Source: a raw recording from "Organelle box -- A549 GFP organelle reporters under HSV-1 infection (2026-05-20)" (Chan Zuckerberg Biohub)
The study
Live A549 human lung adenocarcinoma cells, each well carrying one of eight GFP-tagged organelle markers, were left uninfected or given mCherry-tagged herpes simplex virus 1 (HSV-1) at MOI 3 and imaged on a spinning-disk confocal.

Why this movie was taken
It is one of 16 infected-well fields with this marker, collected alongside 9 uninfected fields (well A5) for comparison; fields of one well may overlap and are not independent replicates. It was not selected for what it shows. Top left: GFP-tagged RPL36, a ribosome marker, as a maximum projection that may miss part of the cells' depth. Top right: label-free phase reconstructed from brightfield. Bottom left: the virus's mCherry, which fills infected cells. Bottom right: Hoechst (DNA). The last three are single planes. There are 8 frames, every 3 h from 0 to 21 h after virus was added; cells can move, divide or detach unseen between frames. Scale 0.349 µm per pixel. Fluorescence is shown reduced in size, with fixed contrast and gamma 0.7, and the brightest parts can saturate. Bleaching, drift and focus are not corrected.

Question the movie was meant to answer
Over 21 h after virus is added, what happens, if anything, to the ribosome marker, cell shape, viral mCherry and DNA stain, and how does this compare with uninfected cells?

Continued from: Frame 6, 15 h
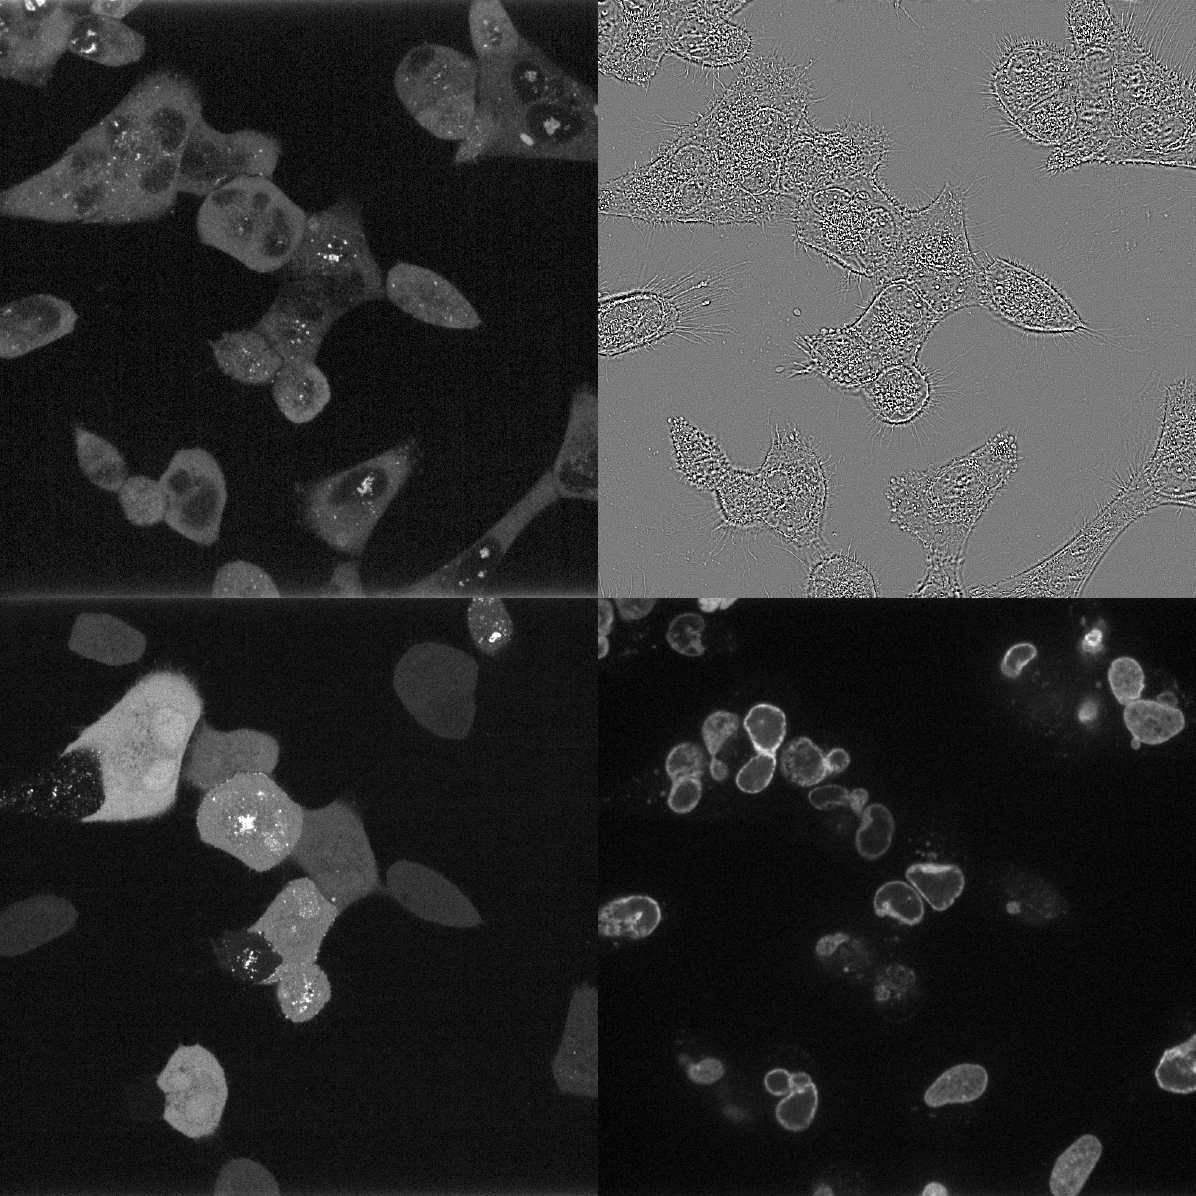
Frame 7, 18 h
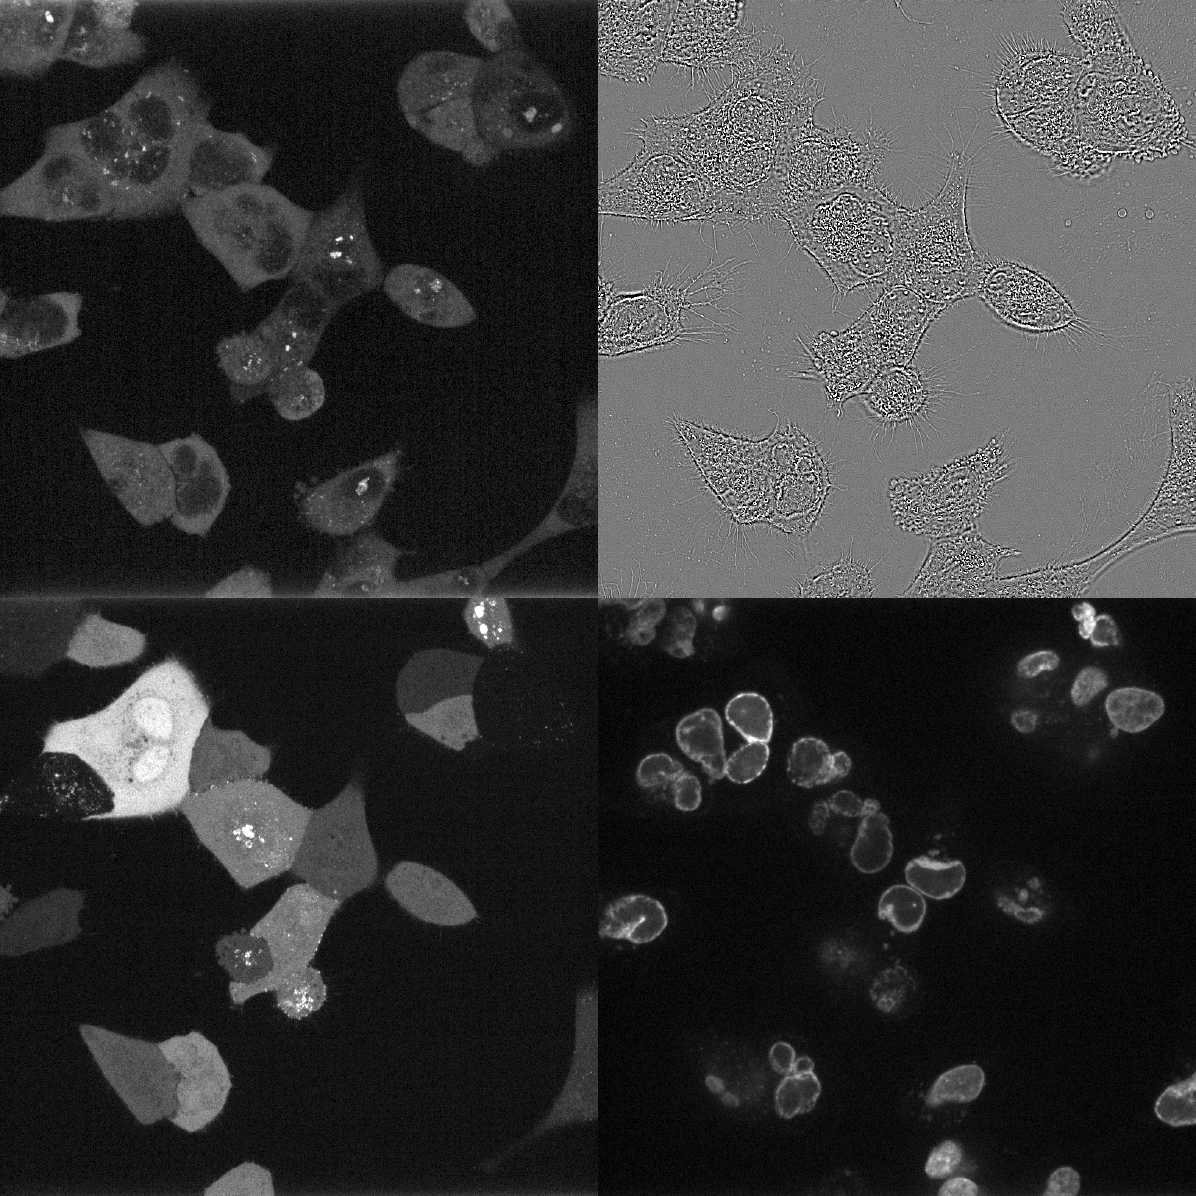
HSV-1 expression has both intensified and reached more cells. The large upper-left body now has very strong mCherry around three nuclei with no boundary between them. Two have mCherry-rich interiors, Hoechst shells and low RPL36, consistent with expanding replication compartments, and the third has swollen with its Hoechst thinned toward a rim, as expected if it now shares an infected cytoplasm. The punctate neighbour lacks clear diffuse mCherry, yet its Hoechst has also thinned toward a rim, so margination may precede detectable reporter. In the lower central cluster, the cell marked by puncta has brightening diffuse mCherry, making delayed infection likely, though the puncta need not be its source.

The spindle-shaped cell right of centre shows bright RPL36 grains over its nucleus as its mCherry nearly doubles on the display scale, so remnants of nucleolar material persist well into viral expression.

Shape changes go several ways. The upper-right cell has rounded up and still has a compact nucleolus, but scattered puncta and a trace of diffuse mCherry just above background suggest infection is beginning. At lower left, the elongated and round bodies have been replaced by one continuous, mCherry-filled triangle beside the teardrop cell, most likely because the two merged. Infection therefore does not simply drive progressive rounding.

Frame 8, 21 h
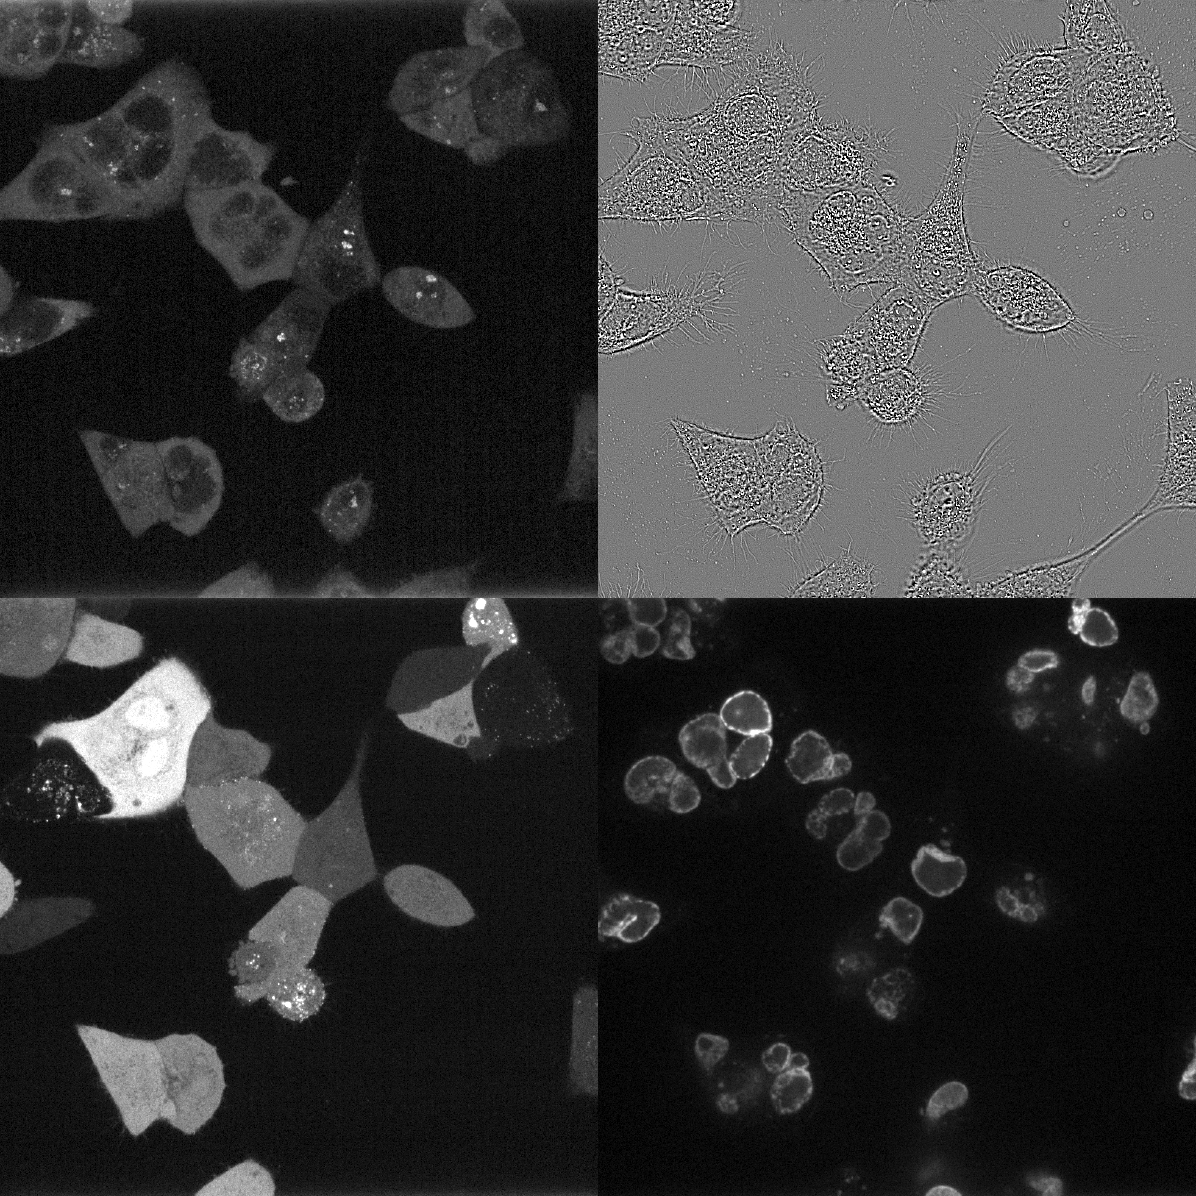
HSV-1 expression is still spreading, with the sharpest change in late cells. The upper-right cell that kept a compact RPL36 nucleolus at 18 h now has only a small remnant. Its Hoechst nucleus is smaller and irregular, and its faint diffuse mCherry has risen further around scattered puncta. Delayed infection probably disrupts subunit assembly there, though focus may alter the apparent nuclear size. mCherry also more than doubles on the display scale in the top-left corner cell and rises steeply in the lower-left triangular body, which now outshines its neighbour. Separate Hoechst profiles lie well apart in that uniformly filled triangle, supporting fusion of two cells.

The lower-right cell has contracted sharply, leaving retraction fibres, without detectable mCherry, so its cause stays open. The punctate upper-left cell still lacks clear diffuse mCherry despite rimmed Hoechst. In the cell below the upper-middle one, the bright puncta have dispersed or left the single plane, weakening the idea of a stable assembly site.

Cytoplasmic RPL36 persists even in strongly infected cells but is about a quarter dimmer than at 0 h, against 11–15% in two uninfected fields. Some ribosome loss is therefore possible, but the two wells' cells differ in thickness and translation is not measured. Uninfected cells meanwhile have grown to cover nearly the whole field, whereas cells here cover under a third, so contraction and cell loss are associated with infection.

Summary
RPL36 is imported into the nucleus, joins pre-60S subunits in nucleoli and returns to the cytoplasm in ribosomes. At 0 h these flat A549 cells showed that route: diffuse cytoplasmic RPL36, dark nucleoplasm and compact nucleoli. By 3–6 h nucleoli had become granular, many cells had contracted onto retraction fibres, and several nuclei were creased or lobed, mostly before detectable mCherry.

Viral mCherry first appeared faintly in two cells at 6 h, filled nine by 9 h, then brightened and reached more cells through 21 h, very unevenly. Host chromatin moved to the nuclear edge from 9 h and formed clear shells by 12–15 h. RPL36-poor spaces lay inside some shells, probably viral replication compartments excluding host DNA and ribosomal material. Nucleoli in infected cells mostly became scattered grains, remnants or undetectable, while several mCherry-negative cells kept compact ones to 15 h or later. Some infected cells probably fused: three nuclei came to share one mCherry-filled body at upper left (12–18 h), and two lower-left bodies became one (18 h).

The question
Largely answered, within a few fields of two wells. RPL36 nucleoli fragment or fade: the largest nucleolar body per nucleus falls from about 46 µm² (0 h) to 25 (6 h) and 8 (21 h), while in two uninfected fields it changes little (44 to 34 and 31 to 35). Part of the fall may be dimming or focus. Other work reports that HSV-1 moves ribosome biogenesis factors out of nucleoli and depletes ribosomal subunits [PMC12204162]. Cytoplasmic RPL36 persists but dims by about 25%, against 11–15% uninfected, so modest loss is possible but not shown.

Cells retreat from 82% to 28% of the field, whereas uninfected cells spread from about 76% to nearly 100% and some divide. mCherry rises from 6 to 21 h and stays at background in the controls. Hoechst shifts from filled ovals to lobed, rimmed nuclei (9–21 h); no clear shells were seen in the two uninfected fields. Margination fits the growth of replication compartments described elsewhere [PMC6832731]. Lobed nuclei also occur without virus, so lobing is a weaker sign. A second infected field shows the same contraction, nucleolar loss and margination.

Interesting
1. Chromatin margination is not matched to mCherry level. The left-edge cell stays dim with a strong rim (12–21 h), and the upper-left punctate cell has rimmed Hoechst without clear diffuse mCherry (18–21 h). Reporter expression may lag or be weak in some infections. Confidence is moderate; staining for ICP4 and ICP8 in the same cells would test it.

2. Infected cells probably fuse. A neighbour's nucleus with compact nucleoli ends up in the upper-left mCherry-filled body by 12 h and loses its nucleolar clumps by 15 h, and another infected field contains a large body with many nuclei. HSV-1 syncytia are known mainly from particular mutants, including some in UL24 [PMC10535440]; the strain here is not stated. Confidence is fairly high that nuclei share a cytoplasm, moderate that it happened by fusion; a membrane dye, or mixing cells carrying two labels, would test it.

3. mCherry puncta lie over cells lacking clear diffuse mCherry (12–21 h). A lower-central cell gained diffuse signal by 15 h and the upper-right cell from 18 h, while the upper-left cell did not clearly do so. Puncta could be transferred virus or engulfed debris. Confidence that they precede infection is moderate, that they cause it low; test with capsid staining, shorter intervals and neutralizing antibody.

